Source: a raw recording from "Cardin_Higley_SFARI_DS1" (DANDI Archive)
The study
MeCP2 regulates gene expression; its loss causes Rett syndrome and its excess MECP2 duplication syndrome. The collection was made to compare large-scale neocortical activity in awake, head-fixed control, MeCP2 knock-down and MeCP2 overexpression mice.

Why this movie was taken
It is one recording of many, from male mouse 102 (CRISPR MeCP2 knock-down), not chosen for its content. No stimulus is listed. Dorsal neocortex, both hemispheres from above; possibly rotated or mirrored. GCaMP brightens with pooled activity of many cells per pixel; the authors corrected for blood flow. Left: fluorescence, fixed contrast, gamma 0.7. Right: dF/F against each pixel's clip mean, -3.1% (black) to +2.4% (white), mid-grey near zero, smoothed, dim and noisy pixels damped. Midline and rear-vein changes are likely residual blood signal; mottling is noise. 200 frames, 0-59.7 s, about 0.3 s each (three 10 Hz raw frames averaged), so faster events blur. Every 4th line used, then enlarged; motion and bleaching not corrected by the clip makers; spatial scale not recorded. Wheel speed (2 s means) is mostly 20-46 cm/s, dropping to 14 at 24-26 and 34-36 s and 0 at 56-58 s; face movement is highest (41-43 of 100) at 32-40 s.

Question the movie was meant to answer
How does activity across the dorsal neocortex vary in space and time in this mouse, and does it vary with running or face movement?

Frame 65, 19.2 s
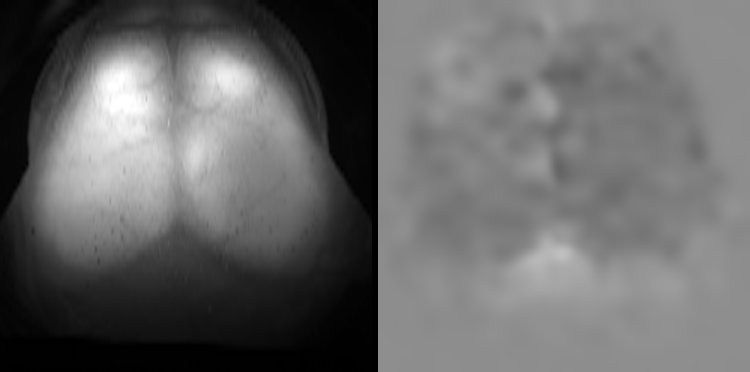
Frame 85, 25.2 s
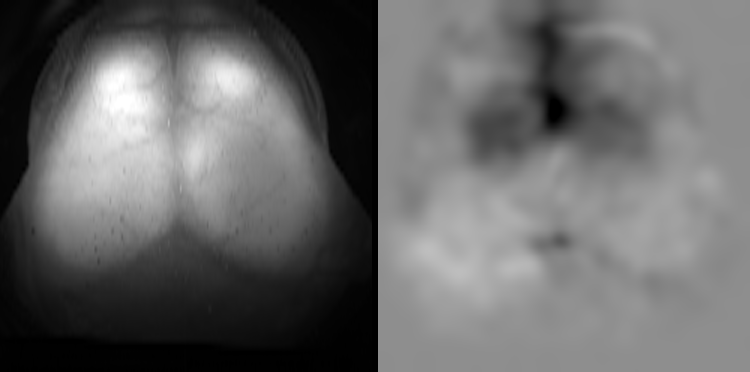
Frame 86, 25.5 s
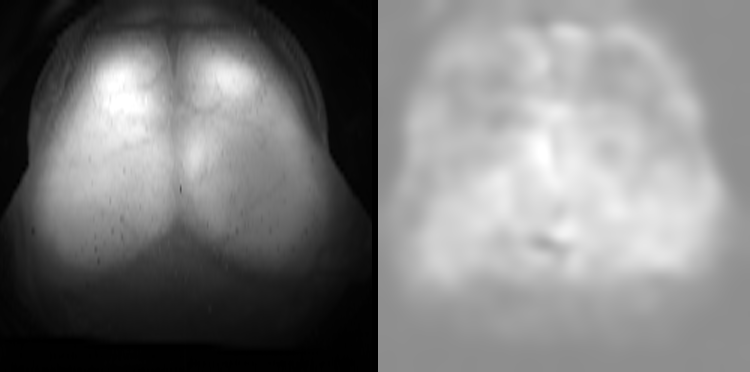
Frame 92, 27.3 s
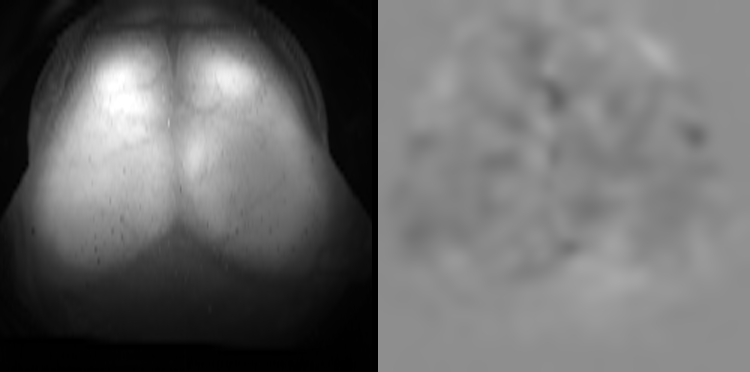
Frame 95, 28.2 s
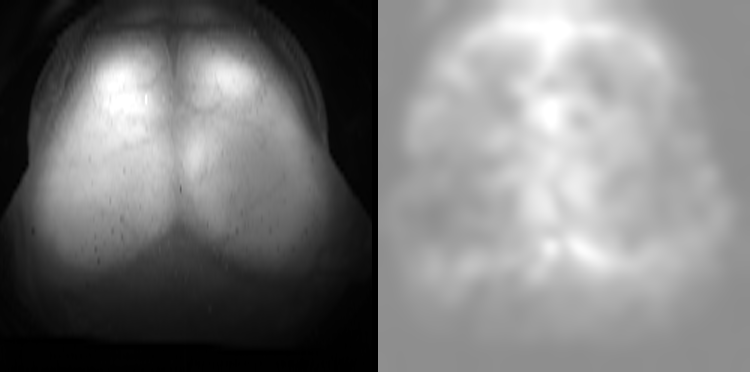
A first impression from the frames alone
Two discrete central regions switch off around slowing and stopping, and stay low after the rest of cortex has begun to recover. The frames show matched central patches well below their mean at 24.6-25.2 s and 57.0-58.5 s. At 25.2 s and 57.9 s they stand apart from both the black anterior midline and the surrounding cortex. At 25.2 s posterior cortex is already above its mean while the patches are still low. Their compact, paired shape suggests loss of area-specific limb motor and sensory drive on top of a global state change. This is inference. The anterior midline darkens at the same times, so venous signal may deepen the trough. The notes say similar troughs occur in another recording of this mouse, another knock-down mouse and a control, so this is not evidence of a MeCP2 effect.

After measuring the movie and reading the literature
Limb cortex probably dims when a mouse stops running
At all six full stops counted in four recordings from three mice, two central spots that probably serve the limbs dimmed more than the brain surface around them predicts, and they brightened again at about the same moment as the rest of the cortex.

What cannot be tested comes first. No calcium-independent channel, raw wheel trace or atlas is provided, so neural cause, exact stop timing and limb identity remain inferences.

When this mouse halts, the dorsal cortex dims and two matched central patches dim most outside the anterior midline and rear vein, to about -3% against about -0.9 to -1.8% in anterior and posterior cortex. The patches swing more than their surround all the time, by a factor of 1.24-1.70. With that gain removed they are still lower than predicted at 6 of 6 full stops after running, in four recordings from three mice, one a control (mean z -1.4 to -2.6). Only 6 of 83 fast-running bins fall below -1.

The strength is uneven. At stops the patches are among the lowest tiles in this movie and in control 16170845, on one side in 16170829, and not in 16170857, where medial frontal tiles are lower. Removing midline and vein signals as well leaves the stop unexceptional in 16170829 and at one stop of 16170857. Graded coupling to speed is weak in 16170829. A second, mostly stationary control gives a weak single stop (z -1.1).

Two parts of the first description fail. Slowing is not enough: at 34-36 s the wheel slows equally, the midline darkens and the patches do not, and only 7 of 21 slow bins dip. Nor do the patches demonstrably stay off longer: they are halfway back at 25.2 s and trail posterior cortex by about 0.05 s over nine recoveries, below the 0.3 s frame.

Could the processing have made it? Three-frame averaging hides lags but cannot create paired patches. The clip-mean baseline makes a rare stop in a running clip look like a dip, so 'off' means lower than running, not silent. Damping of dim pixels exaggerates contrast in the right panel, but the effect survives in the undamped left panel.

The best reading is loss of limb-related activity when the limbs stop, added to a global state change, about 70%. Blood signal or midline light spread keeps about 15%. Face stillness coincides with stops and cannot be separated with so few events.

The biology is known: limb sensorimotor cortex follows running speed positively in voltage imaging (PMC5883328). Calcium imaging shows somatosensory nodes most active in steady walking, although it reports that activity maintained during spontaneous stopping (PMC10120783). What is left is the stop-aligned view in these mice; a real lag or an undershoot below rest needs the 10 Hz data and the wheel trace.

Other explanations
1. Residual or over-corrected blood signal, or light spread from the dark midline: about 15%. For: patch and midline correlate (r = 0.62-0.97), and removing midline and vein weakens the effect in 16170829 and at one stop of 16170857; the record says corrected but only a 470 nm plane is listed. Against: midline dark without patches at 34-36 s, patches dark with bright midline in 16170829 frames 93-94, sub-second return.
2. General quiescence as sole cause: about 8%; as a contributor, likely. For: face movement is lowest at both events, and slowing with an active face gives no dip. Against: partial rank correlation favours speed over face in four of five movies, with 16170829 the exception (0.14 v 0.32). Speed and face cannot be separated with these few stops.
3. Uniform drop seen through higher patch gain: about 5%. Gain is 1.24-1.70, but a residual remains in 6 of 6 stops.
4. Brain motion or focus: about 2%; no lateral shift, axial movement untestable.
5. MeCP2 effect: very unlikely on present evidence, since a control mouse shows it; groups were not compared.
Separate question, delayed patch recovery: unresolved and not needed (about 10%).

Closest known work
NEAREST: PMC5883328 (Shimaoka 2018; passages opened), widefield voltage imaging. Limb sensorimotor cortex depolarises as running speed rises, and the running-correlation map is strongly positive there. Same: area-specific positive coupling of limb cortex to running. Differs: voltage not GCaMP, filters on speed not stop-triggered maps. The Figure 1H-J caption suggests a matching map (figure not seen).
PMC10120783 (wide-field Ca2+; passages opened): S1 nodes most active in steady walk compared with rest. Differs, and goes partly against this reading: walk-level activity is reported as maintained during spontaneous stopping, and in motorised stopping the largest drops are peripheral. Their mice walk at about 7 cm/s.
PMC11931294 (passages opened): early vein blood change with locomotion, relevant to the blood rival.
PMC7556878 (listing only, a check, not opened): locomotion raises pyramidal calcium.
LEFT AS NEW: only the stop-aligned GCaMP appearance in these mice.

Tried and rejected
Delayed recovery: not supported at this sampling. Slowing alone as trigger: fails at 34-36 s and in 14 of 21 slow bins. Pure gain: insufficient. Lateral motion and patch saturation: rejected. Midline spread as whole account: disfavoured, not excluded. MeCP2 specificity: not supported. Focal pair in every movie: not held in 16170857, left only in 16170829.

